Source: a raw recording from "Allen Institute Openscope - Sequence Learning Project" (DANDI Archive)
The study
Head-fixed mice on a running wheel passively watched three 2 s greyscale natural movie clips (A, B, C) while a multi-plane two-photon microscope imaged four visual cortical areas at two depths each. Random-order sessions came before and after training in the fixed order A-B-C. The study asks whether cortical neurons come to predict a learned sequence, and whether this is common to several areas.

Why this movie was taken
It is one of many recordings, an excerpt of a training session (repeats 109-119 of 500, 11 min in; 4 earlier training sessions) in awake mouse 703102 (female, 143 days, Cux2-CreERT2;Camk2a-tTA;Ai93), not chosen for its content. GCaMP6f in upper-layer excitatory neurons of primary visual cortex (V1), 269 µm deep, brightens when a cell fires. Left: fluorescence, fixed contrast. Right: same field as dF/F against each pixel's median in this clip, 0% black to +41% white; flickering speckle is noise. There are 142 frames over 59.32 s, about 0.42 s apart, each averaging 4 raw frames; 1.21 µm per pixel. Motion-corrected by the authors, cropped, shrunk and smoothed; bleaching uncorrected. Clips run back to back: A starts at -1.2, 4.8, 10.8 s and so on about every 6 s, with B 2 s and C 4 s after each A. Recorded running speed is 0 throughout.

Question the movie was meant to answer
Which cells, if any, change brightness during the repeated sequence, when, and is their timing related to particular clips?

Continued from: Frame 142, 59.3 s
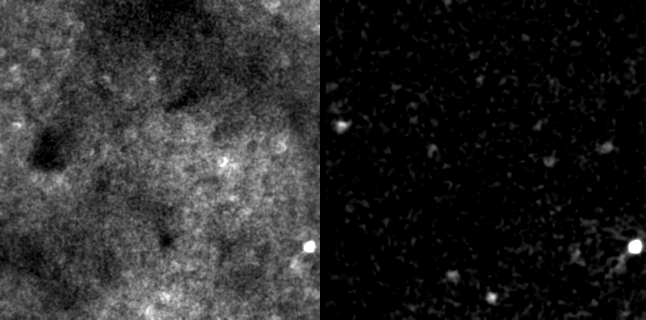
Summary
Excitatory neurons in V1 layer 2/3 receive visual and feedback input. Spikes let calcium in, GCaMP6f brightens, and the signal fades as calcium clears. In this mouse, sitting still, cell-body activity was sparse: usually none to a few cells were strongly bright, and the active set changed within a second or two. A pair was active in A at 0.0 s, a strong cell fired early in B at 7.2–7.6 s, and a central cell fired from 2.9 to 5.5 s and again from 8.4 to 9.7 s. Groups appeared soon after A began at 5.0, 17.2 and 29.0 s, and in mid-B at 1.7–2.1, 7.6 and 43.8 s, and thinned quickly. One neuron fired in bouts from about 30.7 to 35.3 s, through B, C and into A. A near-silent stretch followed from 36.6 to 40.8 s. Diffuse glow, mostly neuropil, rose about 1 s into every B.

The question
Largely answered. Many neurons change brightness, but the most reliable timing is in the neuropil: it rose by roughly 3–8% in all ten Bs, peaking 0.8–1.3 s after onset. Cell onsets were more frequent than chance just after A and in mid-B, with very variable numbers; the A group was nearly absent at 10.9 and weak at 23.1 s. A few cells recurred at one phase in some repeats: two fired faintly 1.2–1.7 s into A (both at 12.2, 24.0–24.4, 30.3 and 42.1 s; one also at 18.5 s), and one fired 0.4–0.9 s into B at 43.3–43.8, 49.6 and 55.5 s, and faintly at 25.7 s. None responded every time; the early-B cell of 7.6 s and the central cell did not stay clip-locked. Before A the field was often silent (28.6, 46.7, 58.5 s), but single cells rose in late C at 4.6, 34.5 and 52.6 s, so anticipation by a few cells is not excluded. Fixed order alone cannot separate clip content from learned prediction.

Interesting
1. The mid-B rise probably reflects B's content, not its place in the order: in a random-order recording from this mouse five days later, it followed all five Bs, even B after B, but not grey or A. The tissue pattern did not shift with it, and it scaled with resting brightness, which argues against movement and uniform light leak. In other V1 recordings, neuropil is more reliable than cell bodies [PMC5519560]. High confidence in B-locking; moderate that it is synaptic or dendritic calcium. A calcium-independent reference dye would test this.

2. The cell bright at 35.3 s is the larger pair member of 0.0 s. It fired in A and B first, once in C at 15.6 s, then in B, C and A, with a rebound at 33.7 s. The early-B cell of 49.6 s became strong only late in the clip. This suggests slow changes in response gain, as described for natural movies in V1 across weeks [PMC8397750]; chance is possible; moderate confidence. Tracking both over all 500 repeats, alongside pupil size, would help.

3. The A-onset group varied greatly in size while the mouse stayed still. Arousal, adaptation or chance could explain this; low to moderate confidence. Relating group size to pupil, and comparing B and C onsets and shuffled order, would separate these.

